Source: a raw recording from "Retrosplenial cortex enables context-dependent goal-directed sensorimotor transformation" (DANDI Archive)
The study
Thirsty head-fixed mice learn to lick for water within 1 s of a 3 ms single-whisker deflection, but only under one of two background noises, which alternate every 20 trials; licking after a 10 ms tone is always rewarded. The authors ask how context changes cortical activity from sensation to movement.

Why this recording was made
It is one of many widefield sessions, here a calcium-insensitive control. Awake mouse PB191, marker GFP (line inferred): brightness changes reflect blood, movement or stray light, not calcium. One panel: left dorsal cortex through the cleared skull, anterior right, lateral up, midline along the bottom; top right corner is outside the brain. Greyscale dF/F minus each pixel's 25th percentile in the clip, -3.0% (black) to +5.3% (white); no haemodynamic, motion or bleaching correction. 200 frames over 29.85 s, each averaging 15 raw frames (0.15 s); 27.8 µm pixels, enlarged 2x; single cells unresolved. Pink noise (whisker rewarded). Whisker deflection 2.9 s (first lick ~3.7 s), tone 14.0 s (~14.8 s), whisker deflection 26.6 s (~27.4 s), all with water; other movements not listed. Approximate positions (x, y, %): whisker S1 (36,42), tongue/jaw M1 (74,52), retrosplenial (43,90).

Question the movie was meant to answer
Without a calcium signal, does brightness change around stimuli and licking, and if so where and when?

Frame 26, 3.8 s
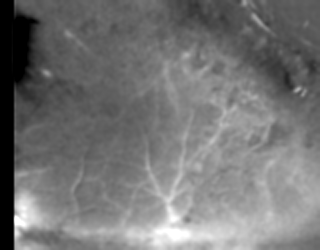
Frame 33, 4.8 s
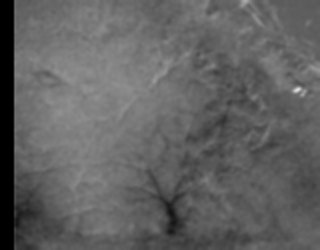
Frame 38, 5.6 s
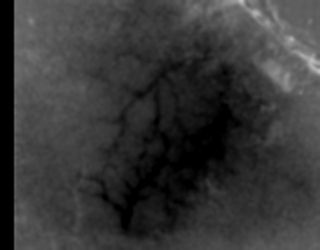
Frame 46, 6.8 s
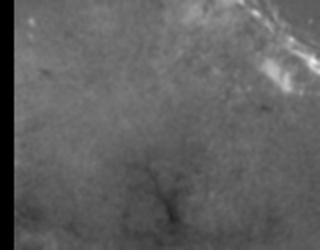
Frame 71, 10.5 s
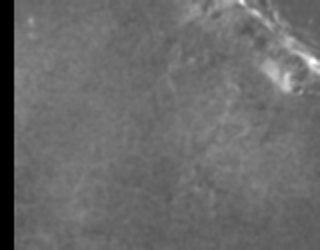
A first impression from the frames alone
A sharp posterolateral blackout appears before the first lick in all three rewarded trials and is absent from both stimulus-free sequences. Seen: a hard-edged area at the display floor appears at 3.3, 14.6 and 27.2 s, about 0.2-0.4 s before each first lick. It is missing at 8.4 s and at 21.3-22.1 s, although the same bright posterolateral streaks and the bright midline veins are present then. Inference: too sharp and sudden for blood; perhaps the pinna, temporal muscle, skin or fur moves into the light path as the mouse prepares to lick. If so, it is an accidental readout of a pre-lick orofacial or ear movement and separates task licking from other movement better than the vessel signals do. The coincidence is 3 of 3 against 0 of 2, so it is small.

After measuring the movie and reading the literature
Ear or fur may shade image around licking
At the ear side of this brain movie a dark patch appears just before the first lick in 3 of 3 rewarded trials, but across six movies it clearly comes first in only 4 of 11 lick trials and also appears without any listed cue, so it is most likely a moving body part or skin edge shading the picture and not a clean sign of preparing to lick.

The fluorophore in this mouse does not report calcium, so changes reflect blood, movement or light. No face video or lick-by-lick record was available, so the cause of the patch is untested.

What is seen: a black patch at the back, ear-side border appears before the first lick in 3 of 3 rewarded trials, 0.25-0.40 s ahead and 0.40-0.55 s after the stimulus. It advances about half a millimetre in one frame, while the central vessel pattern registers within 0-2 pixels, a weak test because this pattern is partly tied to the baseline image. It also re-enters at 16.5 and 29.55 s. In the two movements without stimuli the border only dims, but those movements were weaker (63-64% of maximum against 96-100%), so the 3-of-3 against 0-of-2 contrast is confounded by vigour.

Other movies narrow the claim. With one detector on all six movies, darkening accompanies 9 of 11 lick trials, but begins clearly before the first lick in 4 of 11, at the lick within timing error in 2, after it in 3, and is absent in 2. None of 7 no-lick trials darkens, which favours a link to licking, although only 3 of them are in sessions where the patch ever darkens. Against a task-specific signal, 7 events fall outside listed lick bouts, including the deepest in this mouse's second session. Unlisted licks could underlie some of these.

Best explanation (inferred): an ear, fur or skin margin shades the border during vigorous orofacial or postural movement. The main rival is a head shift moving a static edge shadow; the patch follows the motion component closely (AUC 0.98), and the second session's rippled texture fits that rival. The lead over the lick is expected, because the paper places jaw opening about 0.1 s after the whisker stimulus, before spout contact; this was not measured in these trials.

Frame averaging blurs onset by 0.15 s. Baseline subtraction and clipping exaggerate blackness and sharpness and affect polarity in PB193 and RD051, but do not create time-locked onsets.

The source paper tracks whisker, jaw and pupil and does not mention this edge in the passages read. The nearest known result is that drinking water changes mouse ear posture (PMC9953048); what is left as new is only its possible intrusion into a widefield border. The practical lesson is to mask posterolateral edge pixels around licking. I rate it an artefact.

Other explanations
(a) Head, skull or focus shift moving a static edge shadow (glue, cement, skin), about 20%. For: AUC 0.98 with the motion component; the anterolateral edge dims together with it; rippled edge texture in rec_16214181. Against: 0-2 px vessel registration (weak, because dF/F patterns are baseline-anchored and z or tilt is not tested); frame 97 strong component without blackout; PB193 stays dark 27-29.85 s with little motion.
(b) Blood, under 3%. Against: onset within one frame, smooth outline with no vessel tree; vessel darkening is later and central.
(c) Display/baseline artefact as sole cause, under 5%. Clipping explains apparent blackness and part of the sharpness, not the timing.
(d) Preparatory act specific to licking, about 8%. For: 3/3 in the main clip, 4/11 overall clearly before, 0/7 no-lick trials (3 informative). Against: 5/11 at or after the first lick, 2/11 absent, 7 uncued events.
(e) Stimulus-evoked ear reflex, under 10%. For: darkening in 9/11 lick trials all follow a stimulus, and the main clip cannot exclude stimulus locking. Against: latencies 0.25-1.0 s, 0/7 no-lick trials.

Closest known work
Nearest: PMC9953048 (opened): drinking water reduced 'ear opening' (ear placed up on the head) and all tastants moved the ear forward. Same: ear posture changes around water. Differs: freely moving, after tasting, licking frames excluded, no imaging. Left as new: only the incidental shading of a widefield border around licking, with cause unproven.
PMC12622411 (opened): head-fixed mice, video-tracked ear length and rotation as markers of taste valence; no pre-lick timing or occlusion.
PMC12119086 (opened): GFP signals during behaviour, mostly haemodynamic; names locomotion onset, chewing and licking as strongest drivers of brain movement; no edge occluder.
PMC8285666 (opened): similar whisker-lick task with tdTomato controls; positive signals at midline and frontal regions; no ear-side blackout in passages read.
PMC11177117 (opened): light shielding for widefield, aimed at the eyes.
Searches 22-24, 26, 27, 29-31: no paper found on pinna or fur occlusion timed to licks.

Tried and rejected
Against my own reading: the same-mouse second session looks rippled, not like a clean occluder; AUC 0.98 with the motion component favours a head shift as much as an ear; 0 of 7 no-lick trials darken, which favours a lick link, though only 3 are informative; PB194 has none in 2 lick trials. 'Vessels stay in place' was unmeasured in my first draft; now 0-2 px, with low correlation (0.33) in the largest case.
Rejected: fixed margin; blood; fixed lag to lick (first dark frame -0.4 to +0.6 s). Floor-area detector failed, as it picked up dark cortex in RD039 and PB194; RD039's dark posterior patch is within cortex, diffuse and not the edge patch. Event counts depend on threshold: 30 against 50 grey moves some onsets by 1-2 frames (RD051 by more, 0-6 frames) and uncued counts from 9 to 7.
Data handling: 15-frame averaging limits timing to about 0.15 s, so ties are unresolved and front speed is a lower bound; 25th-percentile subtraction and clipping change apparent polarity, depth and sharpness but cannot create time-locked onsets; 30 s excerpts chosen around lick trials limit how much uncued movement is sampled. First script failed on import.

